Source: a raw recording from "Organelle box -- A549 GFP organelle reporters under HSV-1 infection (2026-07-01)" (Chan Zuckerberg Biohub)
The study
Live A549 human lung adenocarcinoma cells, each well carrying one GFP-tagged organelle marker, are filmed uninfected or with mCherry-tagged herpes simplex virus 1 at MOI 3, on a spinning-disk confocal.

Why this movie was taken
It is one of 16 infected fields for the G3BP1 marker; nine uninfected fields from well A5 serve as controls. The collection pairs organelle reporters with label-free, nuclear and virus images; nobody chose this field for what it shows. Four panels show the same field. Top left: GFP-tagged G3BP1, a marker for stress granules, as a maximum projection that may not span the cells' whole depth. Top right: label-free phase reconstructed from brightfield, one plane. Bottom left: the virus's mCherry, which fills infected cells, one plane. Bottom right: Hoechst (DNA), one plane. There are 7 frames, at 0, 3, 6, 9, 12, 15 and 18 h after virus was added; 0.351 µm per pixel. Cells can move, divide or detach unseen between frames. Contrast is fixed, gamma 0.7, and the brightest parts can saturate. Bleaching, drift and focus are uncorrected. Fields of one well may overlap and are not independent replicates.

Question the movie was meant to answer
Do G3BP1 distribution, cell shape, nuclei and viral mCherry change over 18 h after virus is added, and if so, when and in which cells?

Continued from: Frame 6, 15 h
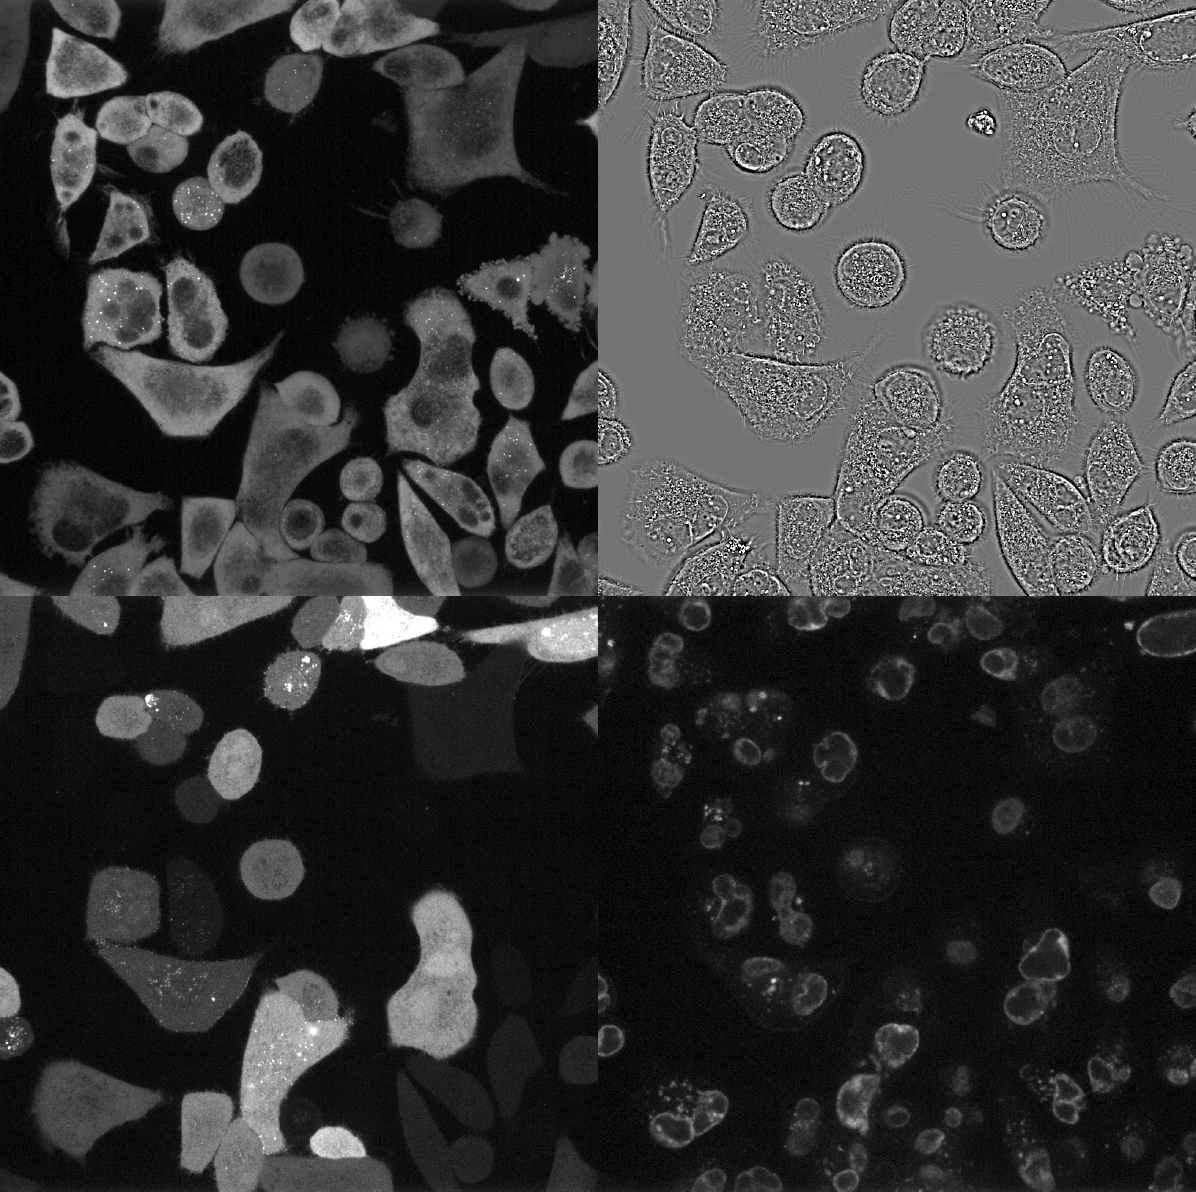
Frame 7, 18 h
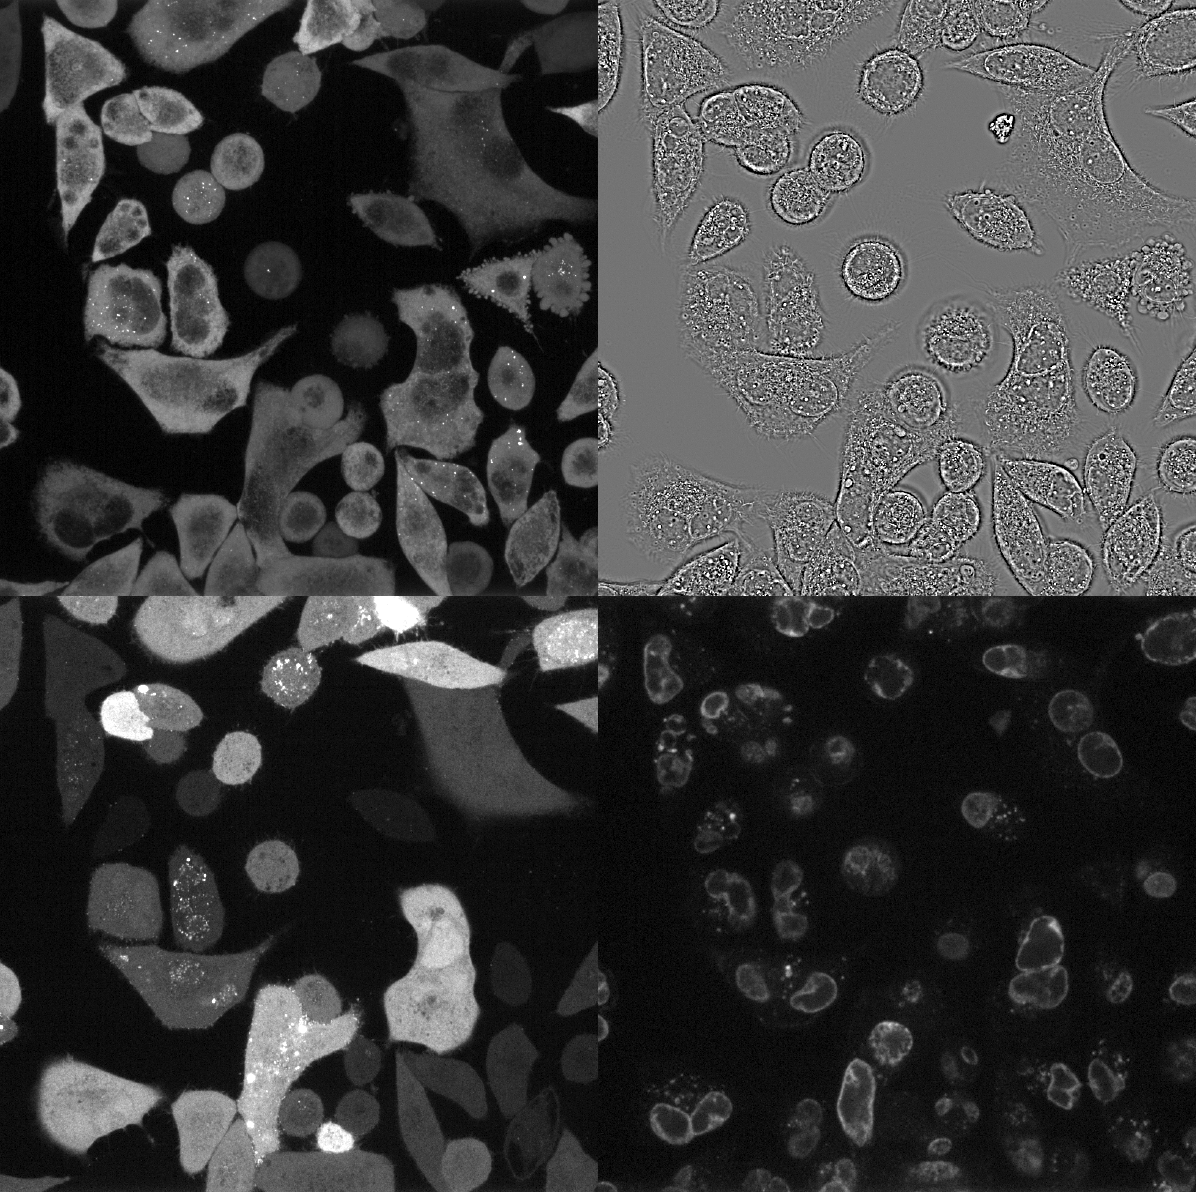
Infection now reaches nearly every cell, while the earliest expressers are rounding up. The lens-shaped and broad lower-left cells keep brightening, and the leading member of the three-cell cluster saturates. Faint mCherry appears in the two left-edge neighbours, the recently divided pair and a formerly round cell that has respread as a spindle, so rounding can reverse before overt expression. The blebbing right-edge cells still lack clear mCherry.

The oval cell repeats the teardrop cell's sequence: it rounds, and its chromatin rim shrinks to a dim patch. The teardrop cell's chromatin is patchily visible again, so focus probably explains part of its earlier loss.

mCherry puncta build up around nuclei in the narrow paired-nucleus cell and the broad cell below it, without matching G3BP1 dots; degradative vesicles or viral assembly sites are possible.

G3BP1 condensation stays selective and changeable. The square cell keeps its dots, now finer and gathered partly over the nuclear region, while the round cell beside the oval one loses about half of its dots. One of the two lower-right cells that formed granules at 9 h gains larger ones while still faintly positive, and the strongly positive broad cell at the top edge gains many small ones. Granules therefore track neither viral load nor infection time simply.

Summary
Productive HSV-1 infection turns A549 cells into virus factories by remodelling the nucleus, loosening adhesion and sometimes triggering RNA condensation; here those steps are poorly synchronised. At 0-3 h the cells are spread, with diffuse cytoplasmic G3BP1, textured chromatin and no viral mCherry. One cell near the top is clearly positive by 6 h, about fifteen by 9 h, roughly twice as many by 12 h, and nearly all by 18 h. In positive cells, chromatin withdraws to the nuclear rim around a hollow interior, consistent with replication compartments displacing host DNA. Many cells contract and round from 6 h, often before detectable mCherry: cell cover falls from about 79% at 3 h to 57% at 12 h, while uninfected fields keep filling in. G3BP1 condenses in only a minority: the first positive cell and its mCherry-negative top-edge neighbour at 6 h, two mCherry-negative lower-right neighbours at 9 h, and scattered positive cells at 12-18 h. Most infected cells keep G3BP1 diffuse. In other work, wild-type HSV-1 strains do not accumulate stress granules, whereas vhs-defective ones form them late (PMC4810271); this movie does not test that mechanism.

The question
Yes, for all four features, with different clarity. Viral mCherry and chromatin change most clearly, beginning in the top cell at 6 h and spreading through the field from 9 to 18 h. Cell shape changes from 6 h, including in cells without mCherry; three uninfected fields instead spread and show few round cells, some of them mitotic, so the contraction is probably an infection effect that precedes the reporter. Hoechst also dims far more than in those fields. G3BP1 changes are real but sparse, clearest in the two lower-right neighbours at 9 h and the square paired-nucleus cell at 15 h. Dense groups of bright dots occur here and in two other infected fields but not in the three uninfected ones, and they do not track mCherry level. Three-hour gaps can hide brief granules, single planes can miss rims, and infected and uninfected cells come from one well each.

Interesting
1. The two lower-right neighbours condense G3BP1 at 9 h, have hollowing nuclei at 12 h, and turn faintly positive by 15 h. Dot-rich cells at 6-9 h in two other infected fields also lack mCherry. Early condensation may therefore belong to a pre-reporter stage of infection, with moderate confidence; whether it delays the virus is unsupported, since granule-free neighbours turn positive at the same time. The pair are probably daughters of one cell, so they may count as one event. Imaging every 10 minutes in G3BP1/2-knockout or PKR-knockout cells, with a phospho-eIF2α stain, would test it.

2. The large cell right of centre holds two nuclei in continuous mCherry from 9 to 18 h, both rim-bound from 12 h; at 6 h a round cell and a separate neighbour lay there. Virus-induced fusion is plausible, with moderate confidence; close overlap remains possible. A membrane marker with z-stacks, mixed-colour cells or a glycoprotein-B-null virus would distinguish these.

3. The blebbing right-edge cells and a dim, rounded cell left of the two-nucleus cell show no clear mCherry at 18 h while nearly all others are positive. They may be dying, uninfected or blocked before reporter expression. Blebbing is clear; its cause is uncertain. Caspase and viability dyes plus ICP4 staining would separate these.

